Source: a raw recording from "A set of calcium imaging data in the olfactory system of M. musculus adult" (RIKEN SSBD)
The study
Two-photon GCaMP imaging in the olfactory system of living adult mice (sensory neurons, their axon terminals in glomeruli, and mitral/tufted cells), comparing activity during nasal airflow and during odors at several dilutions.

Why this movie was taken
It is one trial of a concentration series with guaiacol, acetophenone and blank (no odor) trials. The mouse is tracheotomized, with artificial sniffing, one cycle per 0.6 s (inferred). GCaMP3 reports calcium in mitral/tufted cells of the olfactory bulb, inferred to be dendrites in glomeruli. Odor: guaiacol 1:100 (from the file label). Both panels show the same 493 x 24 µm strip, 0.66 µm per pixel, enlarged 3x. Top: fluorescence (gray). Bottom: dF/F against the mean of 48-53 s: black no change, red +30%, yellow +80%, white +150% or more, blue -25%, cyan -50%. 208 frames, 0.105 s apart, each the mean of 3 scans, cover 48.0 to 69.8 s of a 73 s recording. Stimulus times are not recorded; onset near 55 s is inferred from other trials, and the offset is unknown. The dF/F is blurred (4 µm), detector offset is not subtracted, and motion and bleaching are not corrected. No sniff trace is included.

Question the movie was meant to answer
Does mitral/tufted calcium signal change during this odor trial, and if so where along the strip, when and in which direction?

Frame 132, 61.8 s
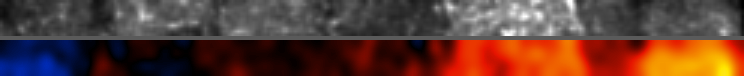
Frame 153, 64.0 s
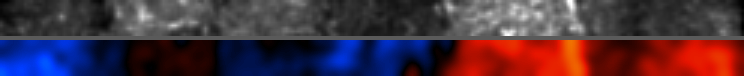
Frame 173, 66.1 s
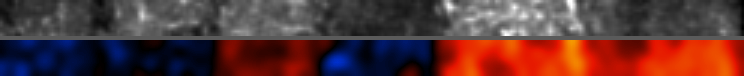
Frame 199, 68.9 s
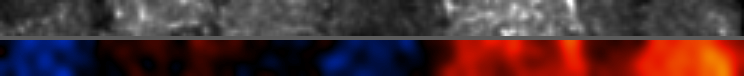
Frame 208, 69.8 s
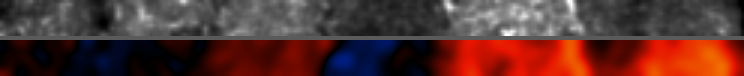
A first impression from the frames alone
One glomerulus steps up when odor drive apparently stops, then holds the raised level for 8 s with its sniff rhythm intact. Seen: the fifth rises only weakly during the odor. Within about 0.2 s near 61.7-61.8 s, as the fourth collapses and the left end goes below its mean, it climbs to nearly 40%. It then swings at about 16-43% to the end, and its raw texture becomes brighter and more net-like. Known: post-odor activity inverted relative to the odor response has been reported in mouse bulb. Inference: release from inhibition by odor-driven neighbours, or a true off response, that persists far longer than GCaMP3 decay. A focus change could contribute, because the level never returns. The abrupt timing, confined to one territory, argues against focus as the whole cause.

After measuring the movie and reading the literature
One glomerulus brightens as the odor stops
In a single trial in one mouse, a patch of brain output cells that had been slowly brightening during a strong odor jumped higher within about one sniff of the odor apparently ending and stayed bright for at least 8 seconds; lifted inhibition may explain it, but the cause was not tested.

The deciding tests could not be run: no repeat of guaiacol 1:100, no valve times, no sensory-terminal imaging, no block of inhibition. What follows is one territory in one trial of one mouse; its cause is untested.

The strip crosses several glomeruli holding mitral and tufted cell dendrites. Most pulse with the 0.600 s sniff before odor. Guaiacol 1:100 drives the first, fourth and sixth territories; that drive fails near 61.4 s.

The fifth territory is strongly driven by acetophenone even at 1:8100. Under guaiacol 1:100 it dips to -0.08, climbs to about +0.21, then goes to 0.37 and 0.40 and declines to 0.26. The step, +0.207, exceeds every null window (maximum 0.055 in this movie) and follows glomerular borders. So the step is real, but it sits on a ramp and takes about one sniff, not 0.2 s.

During the odor its pulsing is smaller and 72-102 degrees late in 4 of 4 windows; afterwards it is 12-26 degrees late in 6 of 6, so nearly but not fully back. The third territory keeps its phase, loses most of its pulsing and recovers with the step. Suppression ending in two territories at once favours lifted inhibition; the plateau needs a lasting excitation as well.

Evidence against: blank and 1:8100 also rise at that time (+0.075, +0.059). Blank slightly exceeds its own null and much of the rise is strip-wide, so an airflow change may supply up to a third. The onset dip is much smaller than the offset step, so constant inhibition fails. The sixth territory also keeps a tail at 1:100 but not at 1:8100, and residual phase delays remain, as lingering odor would give. Mitral/tufted suppression usually accompanies reduced glutamate input (PMC8059884).

Could processing have made it? The dF/F display and 4 µm blur do not: the gray panel shows the step. Averaging three scans (0.105 s) is short against 0.6 s. The 48-53 s baseline sets the zero, not the step. The excerpt stops at 69.8 s, so 'never returns' cannot be claimed. No motion or offset correction was applied; detector offset affects size, not sign. Lateral shift is at most 0.25 px; axial shift is unlikely, not excluded. Slow indicator decay is excluded.

Off responses and ramps are known in mitral cells (PMC4219419). What may be new is their combination with a sniff-phase change in one glomerulus. The source paper was not found and may plot this.

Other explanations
(a) Peripheral origin, about 30%: strong guaiacol suppresses or blocks G5's sensory neurons while present; lower lingering odor or afterdischarge drives them afterwards. For: G6 keeps a tail after 1:100 (0.33-0.45) but not 1:8100 (-0.06); post-odor G5 stays 12-26 deg late and G6 23-113 deg late, as lingering odor would give. M/T suppression usually accompanies suppressed glutamate input (PMC8059884). Against: G1 and G4 go below baseline within about a second; G5 phase is nearer baseline than odor phase. Not excluded.
(b) True rebound without lasting input, about 10%: does not explain the ramp or the plateau.
(c) Airflow or valve transient, about 5% as whole cause, likely up to a third of the size: blank G5 +0.075, gap +0.067, G6 +0.061. Too small and broad for the rest.
(d) Axial focus change, about 5%: neighbours move in opposite directions with glomerular borders, G2 steps -0.01, shift at most 0.25 px; no red channel, so not formally excluded.
(e) Slow GCaMP3 decay: excluded for the step; the same territory falls from about 1.0 to below 0 in about 0.8 s in acetophenone trials.

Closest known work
NEAREST OPENED: PMC4219419 (passages): mitral cells occasionally show off responses, some rise throughout a long stimulus, and no off responses were seen in almost 1000 tufted cell-odor pairs. Same: off responses and slow ramps in bulb output cells. Differs: single cells, not the pooled signal of one glomerulus. Left as new, in one trial: ramp, step and plateau in one glomerulus, with its sniff rhythm late during odor and returning near baseline at the step.
PMC8059884 (passages): glutamate input to M/T dendrites shows slow rises and prolonged increases after offset; M/T suppression nearly always comes with suppressed glutamate. Bears against inhibition as cause; passages read show no step up at offset.
PMC11908152 (passages): stronger excitation goes with more suppression in M/T glomeruli; no offset step in passages read.
PMC6397952 (passages): ON/OFF-like coding of concentration change per sniff, not a plateau.
PMC3610170 (passages): offset responses from sniff bursts in awake mice; unlikely here because the rhythm is fixed at 0.600 s.
PMC7335155 (abstract; opened in a check, searched words had no match): antagonism in sensory neurons; lead for the peripheral rival only.
PMC3578271 (abstract only): juxtaglomerular neurons code odor offset.
Patterson et al. 2013 (odor afterimage): recalled and cited in PMC8059884, not read.

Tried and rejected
Drift (registration). Slow indicator decay. Saturation and repeated frames. Sniff-clock error as cause of the phase shift (G3 and blank). Colour decoding as cause (gray panel). Fixed clock-time step: not rejected, only limited to about a third. Constant subtractive inhibition: rejected, dip 0.08 against step 0.21. An intermediate dose could not be opened.

